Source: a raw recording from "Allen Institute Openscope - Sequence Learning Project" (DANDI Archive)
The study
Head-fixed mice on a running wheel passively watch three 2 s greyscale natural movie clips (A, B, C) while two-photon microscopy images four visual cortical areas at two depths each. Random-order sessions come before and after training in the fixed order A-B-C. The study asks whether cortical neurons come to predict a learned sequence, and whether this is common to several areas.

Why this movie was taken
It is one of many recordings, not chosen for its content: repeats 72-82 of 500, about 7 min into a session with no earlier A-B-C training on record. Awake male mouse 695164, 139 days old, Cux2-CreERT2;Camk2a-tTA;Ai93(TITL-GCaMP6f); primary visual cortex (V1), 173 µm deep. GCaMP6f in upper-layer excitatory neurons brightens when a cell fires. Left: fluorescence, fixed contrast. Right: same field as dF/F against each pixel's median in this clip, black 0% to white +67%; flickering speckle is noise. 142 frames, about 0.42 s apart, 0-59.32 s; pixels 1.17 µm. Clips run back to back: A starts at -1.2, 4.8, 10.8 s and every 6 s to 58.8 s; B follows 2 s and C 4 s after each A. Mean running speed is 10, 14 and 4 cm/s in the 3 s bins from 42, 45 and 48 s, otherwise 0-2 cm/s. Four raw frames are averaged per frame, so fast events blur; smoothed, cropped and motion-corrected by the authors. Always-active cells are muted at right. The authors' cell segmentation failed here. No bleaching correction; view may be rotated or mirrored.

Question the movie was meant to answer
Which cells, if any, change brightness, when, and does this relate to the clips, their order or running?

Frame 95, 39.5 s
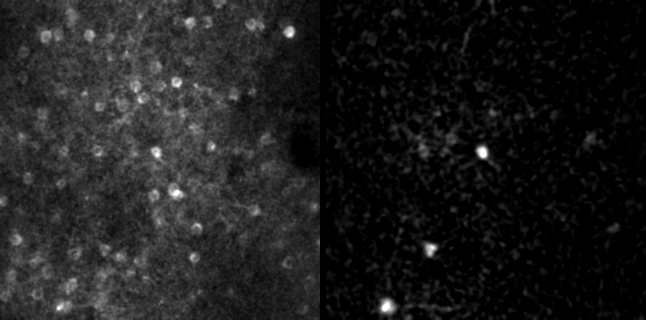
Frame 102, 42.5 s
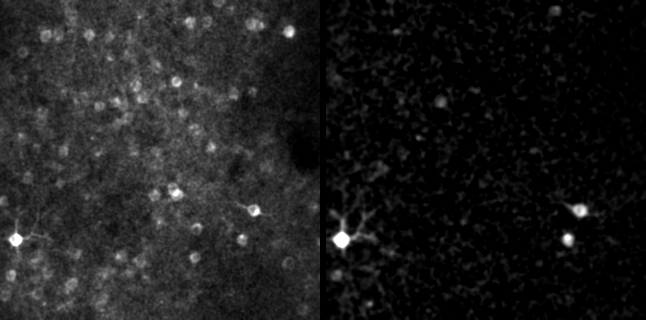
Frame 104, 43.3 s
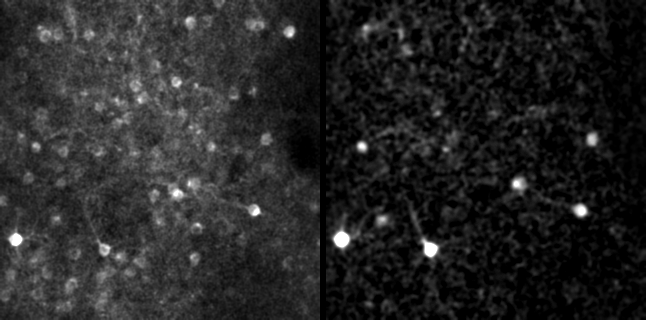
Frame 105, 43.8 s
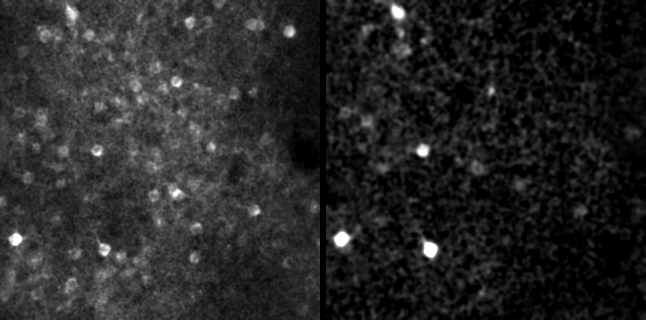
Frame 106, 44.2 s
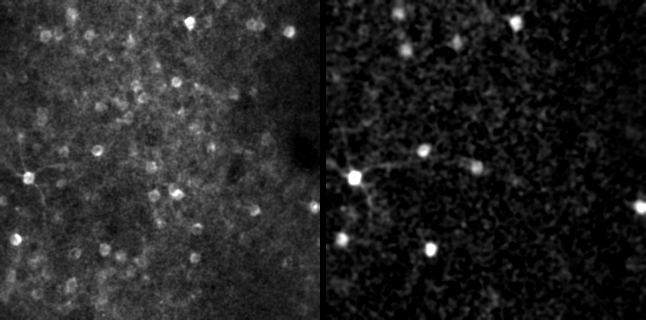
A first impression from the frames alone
The soma-less dendritic array of 45.4 s may recur at the same phase of clip C, including while the mouse is still. Seen: processes radiate from a diffuse patch at 45.4 s, 0.6 s into C and during the run. A patch at nearly the same place is weakly bright at 39.5 s, 0.7 s into C, with faint structure around it, and again at 57.6 s, 0.8 s into C. The mouse was nearly still at both of those times. Inference: a neuron with its soma just above or below the plane, or a deeper cell's apical branches, is driven by the early-C feature, and running or a small refocus only made it more visible. This weakens the reading that the array is mainly a running or focus effect. The dim patches are close to the noise.

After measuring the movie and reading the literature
Fine branches light up early in clip C
In one mouse, a set of fine branches around a blurred spot in visual cortex lit up about half a second into one film clip in 5 of 9 repeats while the mouse was nearly still, more brightly in the one repeat during a run, and again in sessions three days before and four days after, though in the last not when it stood still.

The first reader suspected that a branched array seen at 45.4 s during a run also lights up faintly at the same moment of clip C while the mouse is still. In this movie it does, but not every time: 5 of 9 still repeats, with three showing nothing. In a session four days later the array did not appear in either of the two C clips shown at rest. The z-stack and the average over 500 repeats that would settle focus and parent cell cannot be done here.

What is seen: with ROIs defined only on the 45.4 s frame, the five still frames above 3 SD all fall 0.44-0.84 s into C, and time-shift permutation gives 0 of 10,000, also without the two repeats the reader chose. With patch, spots and somata masked, the branches alone match in the unselected average of still early-C frames (r=0.19; displaced maximum 0.11). The 57.6 s event is mainly the patch. Drift was negligible.

Two other sessions of this mouse register to the same field, and the same branches return early in C: 6 of 6 C clips on day 136, 5 of 10 on day 143. On day 136 the order was random and no training had been recorded, so the response needs no learned sequence. It prefers C but is not exclusive: 4 of 13 A/B clips and 1 of 10 grey periods also passed 3 SD, the latter following an event begun in A.

Running matters. The single running C repeat here was about 5.7 times the still mean, a figure inflated by ROI choice; on day 143 size followed speed (rho 0.86, n=10). But speed-matched grey on day 136 gave 1 of 5 against 5 of 5 for C, and one C clip at zero mean speed gave a full-sized event. Running looks like gain, not cause; a small focus contribution is not excluded.

Whether this is one cell is less sure than I first thought. Outside early C, patch and right branch covary beyond most displaced controls (1, 3 and 9 of 180 as high on the three days), but on day 136 this rests on five events, and in still frames of this movie it is absent (-0.12). Neighbouring somata share the early-C drive. The patch is soma-sized, slightly broader than focused somata, and decays more slowly than the branches, so a layer 2/3 soma just out of focus is the likeliest source; that is inference.

Movie-locked episodes with stable timing and varying gain are known (PMC8397750), as is stable locomotion modulation (PMC5289925). This is an ordinary new example in one mouse. A fading of the still response over days is only a lead.

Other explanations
1. Running or focus alone. Against: 5 of 9 still repeats, 0 of 10,000; 1 of 1 at zero running on day 136; speed-matched grey only 1 of 5. For: size grows with speed; 0 of 2 still C on day 143; static correlation drops 0.03 in the run. Sole cause about 5%; minor focus contribution about 30%, untestable without z data.
2. Several neurons sharing an early-C drive. For: somata at (97,151), (265,138), (156,152) also brighten early in C; covariation outside C is mixed, and on day 143 absent or weak (pairwise r -0.08 to 0.19). Against: near-equal scaling of the parts, and five day-136 events outside early C in which patch and branches rise together. About 25%.
3. Field-wide neuropil rise. Against: background-subtracted, band-passed, displaced-template nulls; the brightest neuropil frames (105, 104, 106) are not early-C. About 2%.
4. Noise. Under 1% for the ensemble; individual dim events such as frame 138's branches may be noise.
5. Patch is a deeper cell's thick trunk. Against: soma-sized profile. About 20%.
6. Learned A-B-C prediction. Against: 6 of 6 on day 136 in random order. About 2%.

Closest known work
NEAREST: PMC8397750 (opened, passages): V1 neurons answer repeated movie clips in sparse episodes stable in time but unstable in gain across weeks. Same: a fixed moment in a clip, days apart, with varying size. Differs: population data; it says whether behaviour explains the episode-specific gain is not clear. What is left as new here is only one example, seen in out-of-soma branches, whose size follows running in one session.
PMC5289925 (opened, passages): locomotion modulation of V1 neurons stable over 14 days; size-tuning stimuli, cell activity rather than branches.
PMC10192216 (opened, passages): same mouse line, L2/3 somata at 175 µm and apical dendrites at 50-75 µm over days; Gabor and flow stimuli.
PMC6879601 (abstract only): L2/3 tuning robust to dendrite removal.
PMC6974354 (abstract only): layer 5 tuft signals coupled to trunk and soma.
PMC8967903, PMC11575896 (abstracts only): running modulates mouse V1.

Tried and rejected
Could processing produce it? Four-frame averaging and the clip-median baseline blur and scale events but cannot place them at one clip phase; ROI choice on frame 109 inflates that frame, not the other repeats or days. My earlier correlations of 0.31, 0.51 and 0.57 still included the patch and spots, so I replaced them with branch-only values 0.19, 0.44 (day 143) and 0.42 (day 136). My earlier '0 of 10 grey' used a narrower window (C+0.4-1.0 s); with 0.3-1.0 s it is 1 of 10. The comparison with three neighbouring somata (0.07-0.21) was too small a null and was replaced by 180 displaced ROIs, which lowered my confidence in one cell. Also tried: regressing out the median image leaves the same early-C frames on top; templates from other arbors are mostly not early-C locked, but the one from the upper field in frame 109 has some early-C frames; frame-to-frame similarity of still events without the template was too noisy.

